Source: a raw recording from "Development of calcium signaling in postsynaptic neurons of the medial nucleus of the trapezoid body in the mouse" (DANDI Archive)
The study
The medial nucleus of the trapezoid body (MNTB) is an auditory brainstem relay of glycinergic neurons, each driven by a giant glutamatergic synapse, the calyx of Held. Calcium was imaged in slices from mice aged one day to three weeks, spanning hearing onset (about day 12), while receptor agonists or trains of electrical stimuli were given.

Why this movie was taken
It is one of many recordings collected to compare receptor-driven calcium signalling across ages; it was not chosen for what it shows and may be uneventful. Slice from a female mouse, postnatal day 7; AMPA, agonist of AMPA-type glutamate receptors, is applied, but times and doses are not stored. Widefield GCaMP fluorescence, brighter when calcium rises. Left: fluorescence, fixed contrast, not bleach-corrected. Right: smoothed change from the first 40 s, roughly bleach-corrected using the last 40 s (black -6.6%, dark grey none, white +19.8%); background not subtracted. Motion is uncorrected: paired light and dark edges suggest movement, slowly darkening cells may be bleaching, and bands or uniform shifts may be optical. 100 frames, every second raw frame, about 6 s apart, 0 to 594.7 s; pixels binned 4x4. Scale not recorded; orientation may be rotated or mirrored.

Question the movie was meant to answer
Does fluorescence in P7 MNTB neurons change during a recording with AMPA application, and if so when, in which cells and for how long?

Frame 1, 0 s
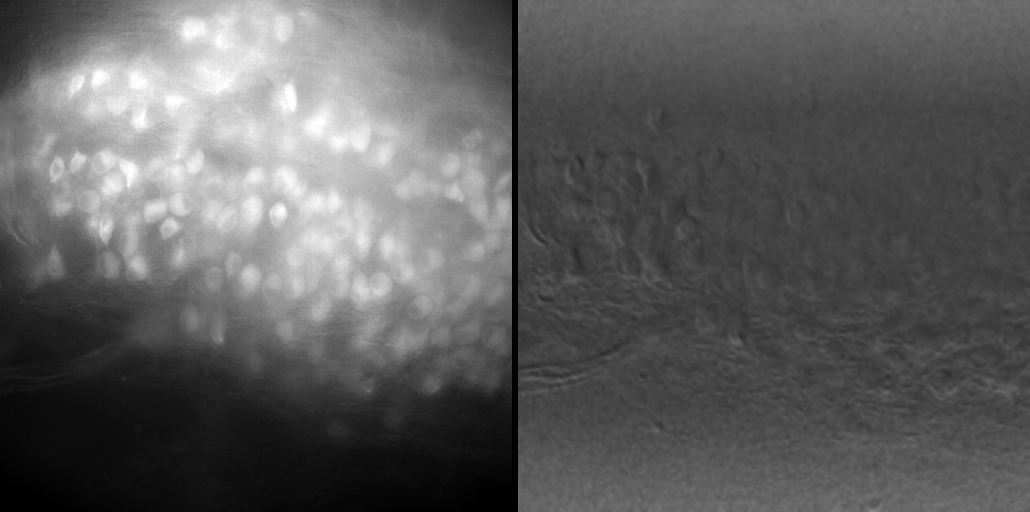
The tissue is a band of MNTB principal neurons, the glycinergic cells that turn precisely timed excitation from the opposite ear into inhibition for other auditory brainstem nuclei. Their rounded, GCaMP-bearing somata crowd together across the slice, the sharp ones near the focal plane and the hazy ones deeper. A few have bright rims around dimmer centres, probably because the indicator is kept out of the nucleus. The calyces that normally drive them are not distinguishable here.

At P7, before hearing onset, other work shows that each neuron usually already has one dominant calyx. Glutamate from it opens AMPA receptors; sodium entry depolarizes the cell, voltage-gated calcium channels open, and calcium-permeable AMPA receptors may add calcium directly. Bath AMPA bypasses the terminal and tests this postsynaptic machinery, along with the pumps, exchangers and mitochondria that then clear the calcium.

For now the neurons look at rest: no soma stands out as a filled bright shape against the baseline. The paired light and dark edges around cells and fibres fit a slight tissue shift, not calcium. Brightness differences between somata cannot rank their calcium, since indicator expression and depth also differ. Whether AMPA has yet reached the slice is unknown.

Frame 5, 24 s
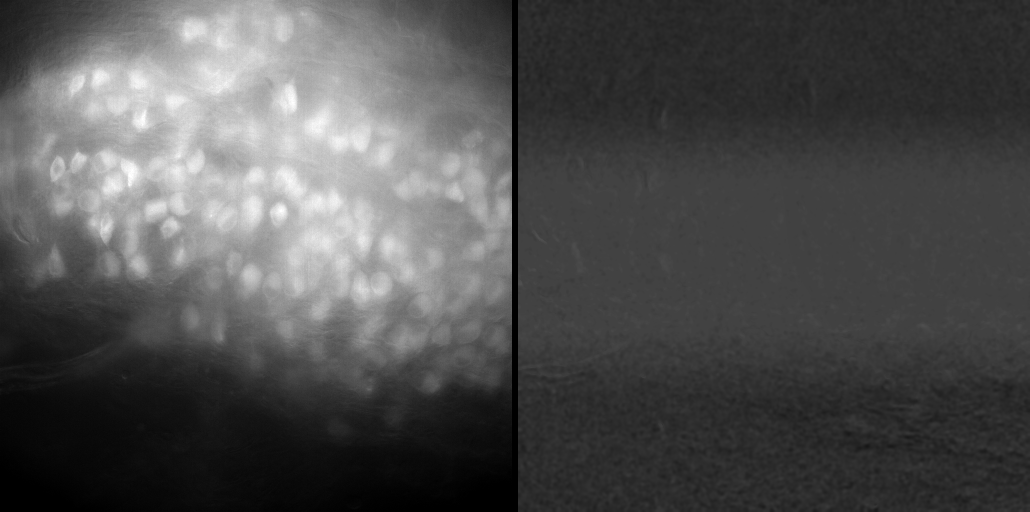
The MNTB neurons stay quiet through the first 24 s: no soma, alone or with its neighbours, brightens as a filled cell body, so no AMPA-driven calcium rise is detectable yet. The broad bands that lighten and then darken run straight across both the cell-rich nucleus and the nearly cell-free tissue beside it, ignoring cell outlines, so they are illumination or camera shifts rather than calcium. The faint paired edges around somata and fibres fade as the slowly drifting tissue passes through its average baseline position, not because it has settled.

This quiet is plausible for a slice. Before hearing onset, bursts arising in the cochlea drive these neurons in the intact animal (PMC8871368), but slicing cuts that input away, probably leaving resting calcium to be held low by pumps and exchangers. Two limits remain: single-spike transients could fall between samples about 6 s apart, and a steady elevation already present would be absorbed into the baseline, which includes this period.

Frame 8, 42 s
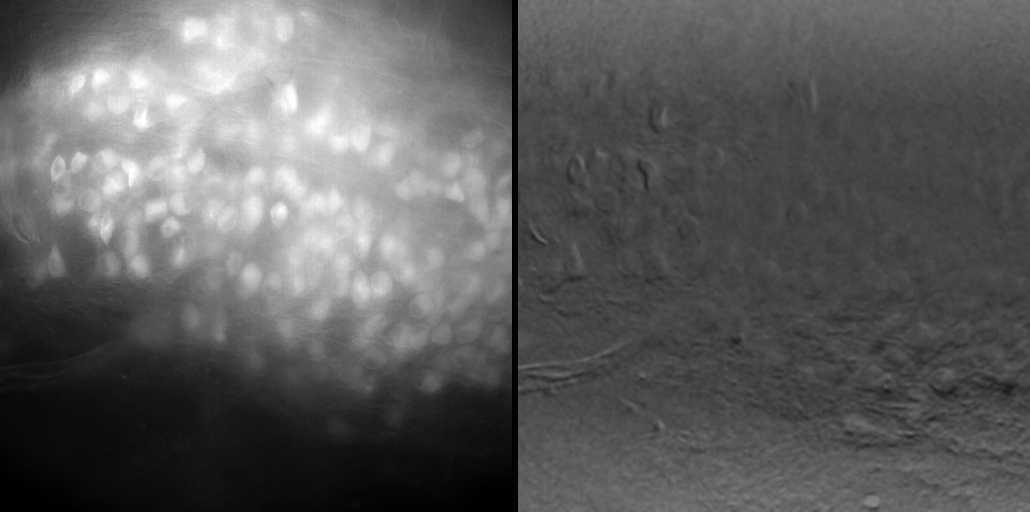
The MNTB neurons still show no AMPA-type calcium response at 42 s. What grows instead is a steady displacement of the tissue: from 30 s on, light and dark edges strengthen together around somata, along the fibre bundle beside the nucleus and through the sparsely labelled margin. Calcium entering through AMPA receptors and voltage-gated channels should brighten whole cell bodies, not one side at the expense of the other. Having drifted through its average position, the tissue is now moving out the other side. Perfusion flow or slice relaxation could cause this; swelling is possible but untested.

One small rounded spot in the nearly cell-free tissue brightens slightly, but it could be a cell or particle shifting into focus. The lightening at both field edges crosses tissue with and without neurons, so it is probably optical. Whether AMPA has arrived remains unknown.

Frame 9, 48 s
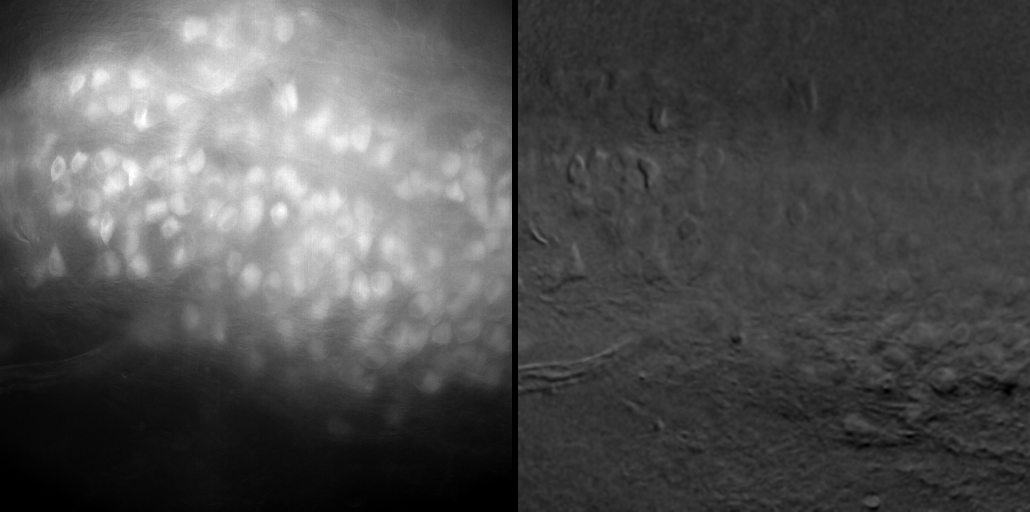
The MNTB neurons still give no clear calcium response at 48 s. Along the margin of the nucleus, a few somata look marginally lighter than the tissue between them, which is where I would look for an early AMPA response. However, most were already faintly visible at 42 s, and the clearest one carries a dark edge along one side, so displacement or a small focus change explains them at least as well. Receptor-driven entry should make these cell bodies fill in and keep brightening over the next samples; drift should only deepen their paired edges, as it is doing now around these somata and the neighbouring fibres.

The lightening at both field edges has vanished within 6 s while a band across the middle has lightened, cutting across neurons and neuropil alike. That quick reversal supports an optical origin. The neurons' silence cannot distinguish AMPA not yet having arrived from too weak a dose.

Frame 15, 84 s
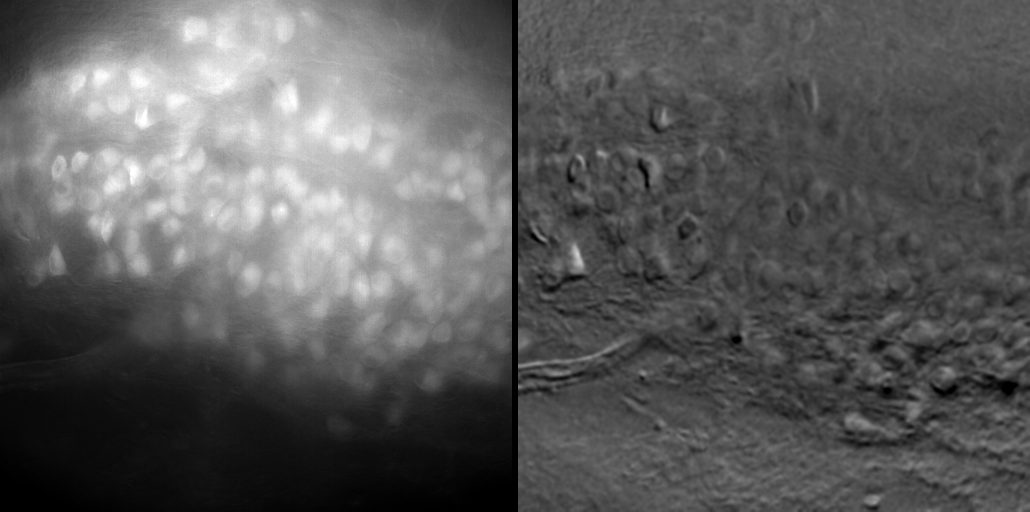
One cell at the edge of the nucleus now gives the first plausible calcium rise. This triangular cell, only slightly light through 60 s, fills in abruptly by 66 s and stays bright to 84 s, also standing out more in the fluorescence itself. The slower growth of paired edges elsewhere does not match that step, although the dark line along its base means movement or refocusing contributes.

If it is calcium, about 18 s without recovery suggests continued entry or weak clearance rather than one brief burst. Its neighbours do not join, so a nucleus-wide AMPA response has not begun. The cell could be seeing AMPA first, firing spontaneously, or losing calcium control after slicing damage; its shape does not show whether it is a principal neuron.

The other marginal somata I flagged at 48 s mostly deepened their paired edges, supporting tissue displacement over early AMPA-driven entry.

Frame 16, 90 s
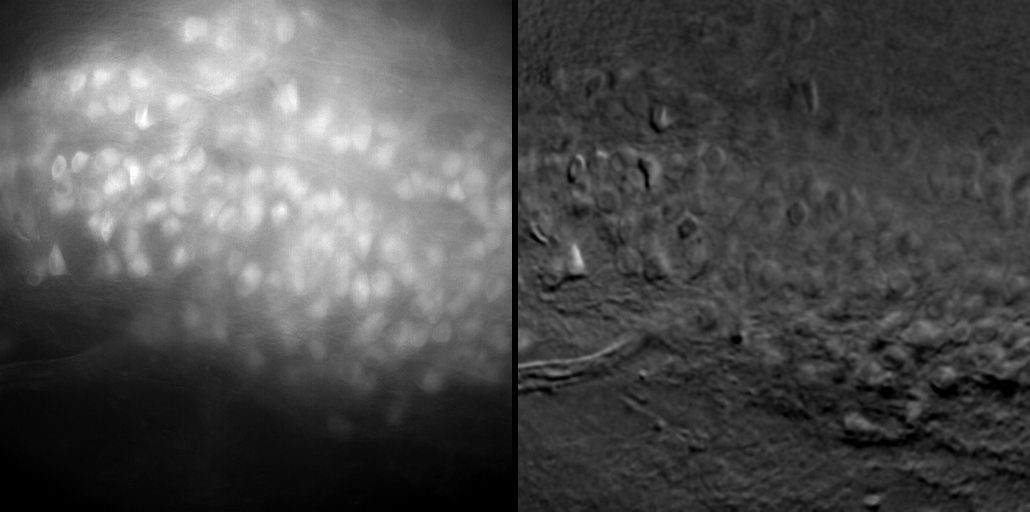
The MNTB neurons show no shared calcium rise at 90 s. Within one sample, bands toward opposite edges of the field dim, taking in the sparsely labelled tissue beyond the margin, while the middle of the nucleus is almost unchanged. Neurons clearing calcium should dim as separate cell bodies, so this loss is probably optical, like the earlier reversing bands. The somata along the margin keep much the same light patches and dark undersides against the dimmer background, which fits continued displacement rather than AMPA-driven entry.

The triangular cell stays bright through the dimming, about 24 s after its step, with no spread to neighbours. If this is calcium, entry is still matching clearance, longer than I would expect after one brief burst. A cell shifted into a new focal position would also hold a plateau, so persistence alone does not settle it, although the step was far quicker than the tissue's steady drift. A later decline while its edges stay displaced would favour calcium.

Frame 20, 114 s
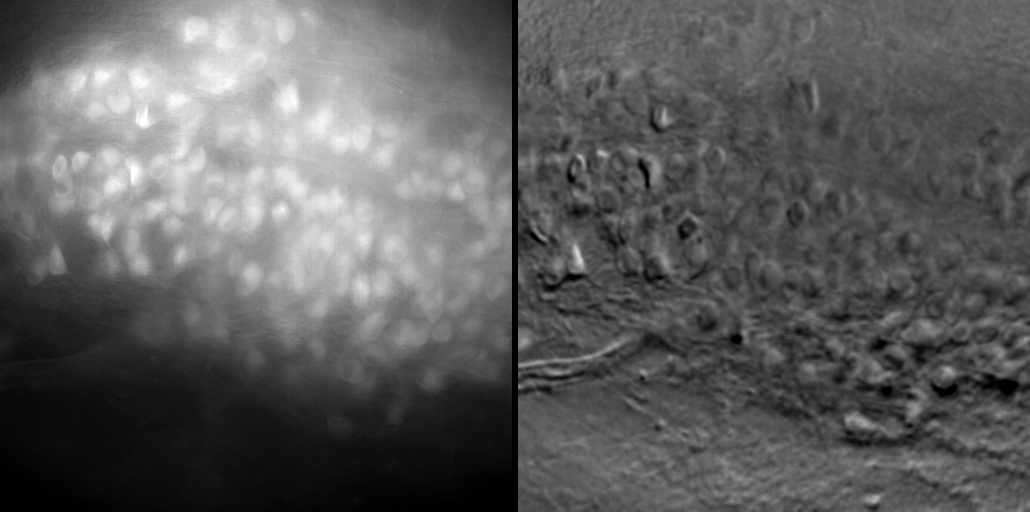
The MNTB neurons show no AMPA-type calcium response between 90 and 114 s: no group of somata fills in, and the light patches along the nuclear margin keep their dark undersides. The lightening at 114 s appears within one sample and is strongest toward two opposite field edges, including tissue with almost no labelled neurons, so it repeats the earlier optical shift rather than reporting calcium entry.

The triangular cell has now held most of its brightness for about 48 s, with no neighbour joining. The tissue is still drifting at much the same slow pace as in the first minute, while this cell's signal stays nearly flat after its abrupt step. Slow drift alone explains that poorly; a calcium rise with slow clearance explains it better, although a change of focus could add to it. Tonic depolarization, spontaneous firing or damage could each keep calcium up in one cell, and one isolated cell is poor evidence that AMPA has arrived.

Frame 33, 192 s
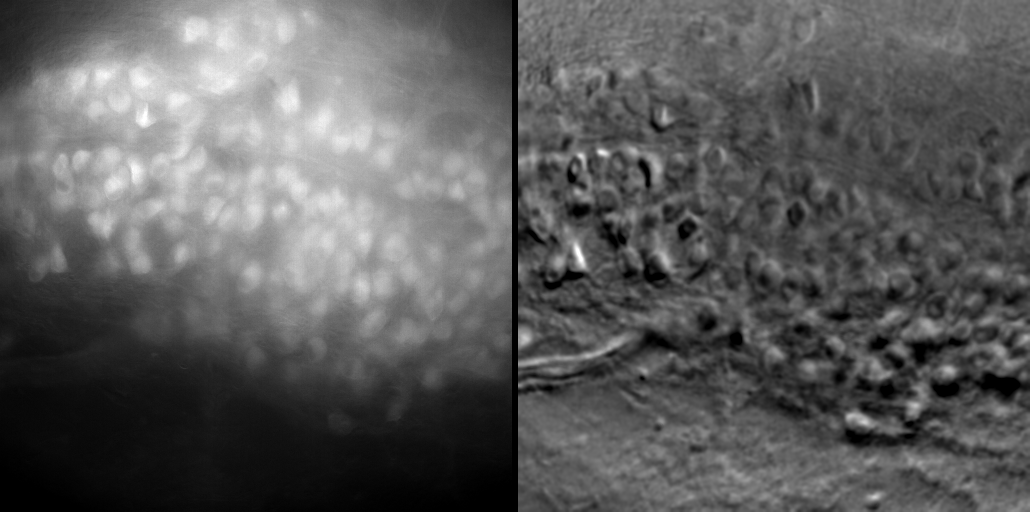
Between about 140 and 190 s the labelled tissue probably gives the first shared response of the recording, and it is weak. Fluorescence stops falling at about 140 s, rises to a peak near 156 s, about 1% above its previous trend across the nucleus and more in labelled tissue with few somata, and is back on trend by about 190 s. The nearly unlabelled tissue on the other side scarcely joins in, so this is not the earlier banding, although that also lightens the field edges. In other recordings of this dataset, AMPA or NMDA evokes much larger rises starting at about 140–155 s, so this timing fits agonist arriving. Individual somata do not stand out, so neuropil, deeper cells or glia may contribute most. A solution or illumination artefact is possible.

The slice keeps drifting throughout, deepening light patches and dark undersides around somata and along the fibre bundle. The triangular cell fades a little and its signal narrows to a streak beside a dark base, which suits slow calcium clearance plus refocusing. Its rounded neighbour lightens on one side and darkens beneath, still weak evidence of recruitment. A few somata darken at their centres, probably from focus loss or bleaching.

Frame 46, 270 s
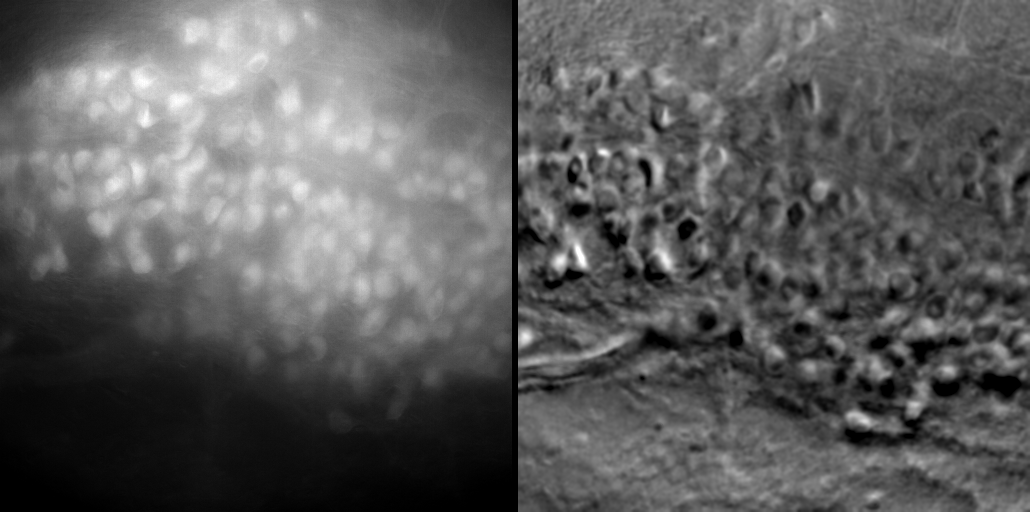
About a dozen MNTB cells now show small calcium rises within one minute, between 198 and 258 s. One rounded cell brightens by about 7% from 198 to 216 s, then loses half of that within about a minute, falling back to a bright rim. An elongated strip beside it, perhaps a process or a deeper cell, climbs from 204 s to about 240 s. The triangular cell's neighbour, until now weak evidence, jumps by about 6% from 216 to 228 s and fills out. A rim-bright elongated soma near the opposite margin rises around 200 s, and another rounded soma deeper in the nucleus fills from about 222 to 246 s and stays bright to 270 s.

Most of these rises take 12–24 s while the slice drifts smoothly, so displacement or refocusing does not explain their onset. Fast entry followed by slower extrusion and mitochondrial uptake does. The onsets are staggered, so these cells are recruited singly rather than as one nucleus-wide event.

This burst of activity follows the weak shared rise near 156 s by about a minute. AMPA may be depolarizing the most sensitive or exposed neurons until they fire, or raising activity in local circuits; spontaneous firing or failing calcium control could also look scattered. Most neurons still do not respond visibly.

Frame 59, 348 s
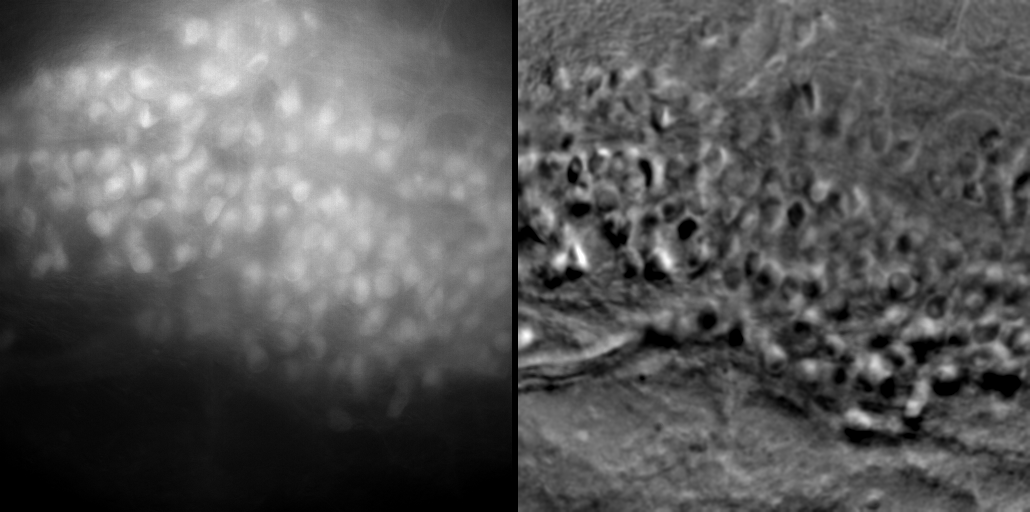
Calcium falls back slowly in the MNTB cells that rose between 198 and 258 s. The rounded cell is almost back to its starting level by 348 s, and the strip beside it, the triangular cell's neighbour and the soma deeper in the nucleus each lose part of their gain while remaining lighter than before. A rise lasting tens of seconds and a decline lasting minutes suit extrusion by pumps and exchangers, with mitochondria perhaps releasing stored calcium and slowing the fall. Continued low-level AMPA current could do the same; bleaching and refocusing add to the loss.

New recruitment almost stops. Next to the deeper soma, a crescent brightens by about 3% between 306 and 330 s and starts to fade by 348 s, so a small calcium transient fits it better than displacement. A marginal cluster and a slender, process-like structure strengthen more gradually, alongside dark edges, which suits slow refocusing.

The slice jolts sideways for one sample near 276 s and returns; its sideways drift nearly ends by about 300 s. Waning after a clustered onset fits the tail of a response at least as well as chance spontaneous activity.

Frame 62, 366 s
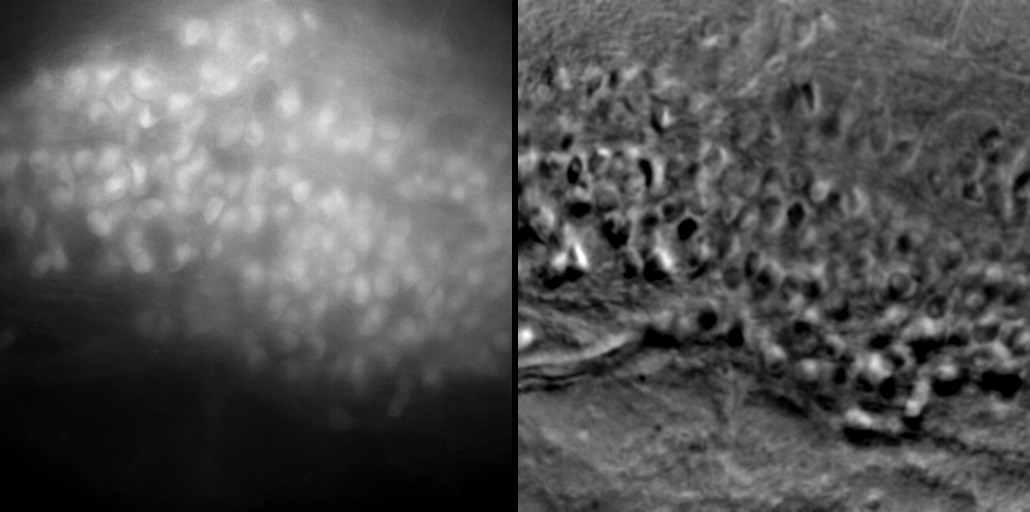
The MNTB neurons show almost no new calcium activity between 348 and 366 s. One small soma in the marginal cluster finishes brightening by about 360 s, a gain of about 1%, and none of the earlier candidates recovers. The light patches and dark undersides along the nuclear margin, and the paired edges of the fibre bundle, keep nearly the same shape and strength, so the slice is almost still over these 18 s. That makes the quiet more informative, because a sizeable AMPA-driven rise in many cells should now stand out without growing edges to obscure it.

The sparsely labelled tissue beyond the margin darkens slightly, without cell outlines, so this is probably another optical shift rather than calcium clearance. The dark-centred somata stay equally dark, which fits a lasting focus change or accumulated bleaching better than ongoing calcium extrusion. If AMPA caused the earlier scattered rises, its effect has largely subsided, perhaps through wash-out or receptor desensitization; with no application times, that cannot be checked.

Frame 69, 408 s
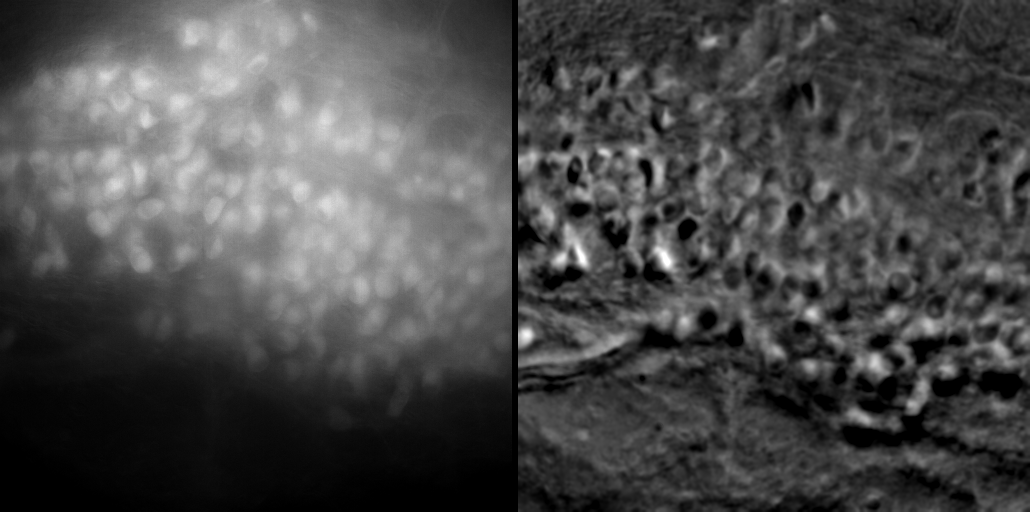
A second group of MNTB cells begins to show calcium rises between about 384 and 408 s, after nearly a minute with little recruitment. A soma in the middle of the nucleus brightens by about 4%. Two small neighbouring somata at the nuclear margin step up from about 396 s, and a bright elongated cell near that margin is climbing at 408 s, with four or five smaller rises elsewhere. The slice hardly moves, so displacement is a poor explanation for rises this quick, and the cells are scattered rather than adjacent, so a local focus change is too.

The staggered onsets resemble the first group rather than one synchronized AMPA wave. A few neurons probably reach threshold separately and admit calcium through voltage-gated channels, driven by a lingering or repeated agonist, by local synaptic input or by their own excitability; the movie does not report which.

Meanwhile the field alternately dims and lightens between samples, most strongly toward its edges, with sparsely labelled tissue following. That is probably optical. Most somata, including the first group, show no renewed rise.

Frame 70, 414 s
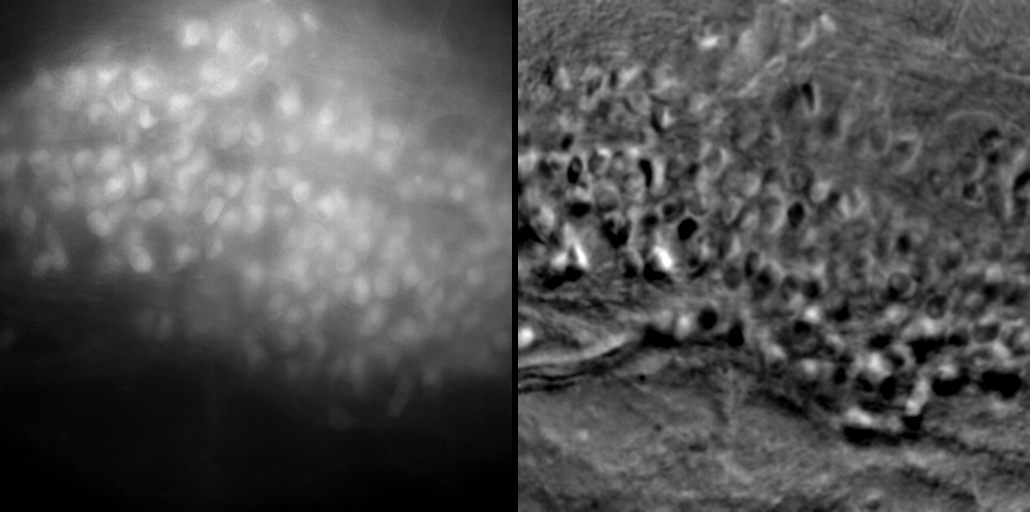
The second group of MNTB cells reaches its height between 408 and 414 s. The two small somata at the nuclear margin brighten further, and the elongated cell near that margin comes to its peak, about 4% above its level at 390 s. These cell bodies fill while the slice stays still and most neighbours keep their patterns, so calcium entry in a few neurons remains the best explanation. Most of the nucleus takes no part, so this is scattered recruitment rather than a shared AMPA response.

The tissue beyond the nuclear margin, which holds almost no labelled cells, also lightens within this one sample. That broad change has no cell outlines and repeats the optical shifts seen since the start. Unlabelled or dim glia and fibres could in principle contribute, but nothing here calls for them.

The triangular cell and the dark-centred somata are unchanged in shape, and the fibre bundle holds its position.

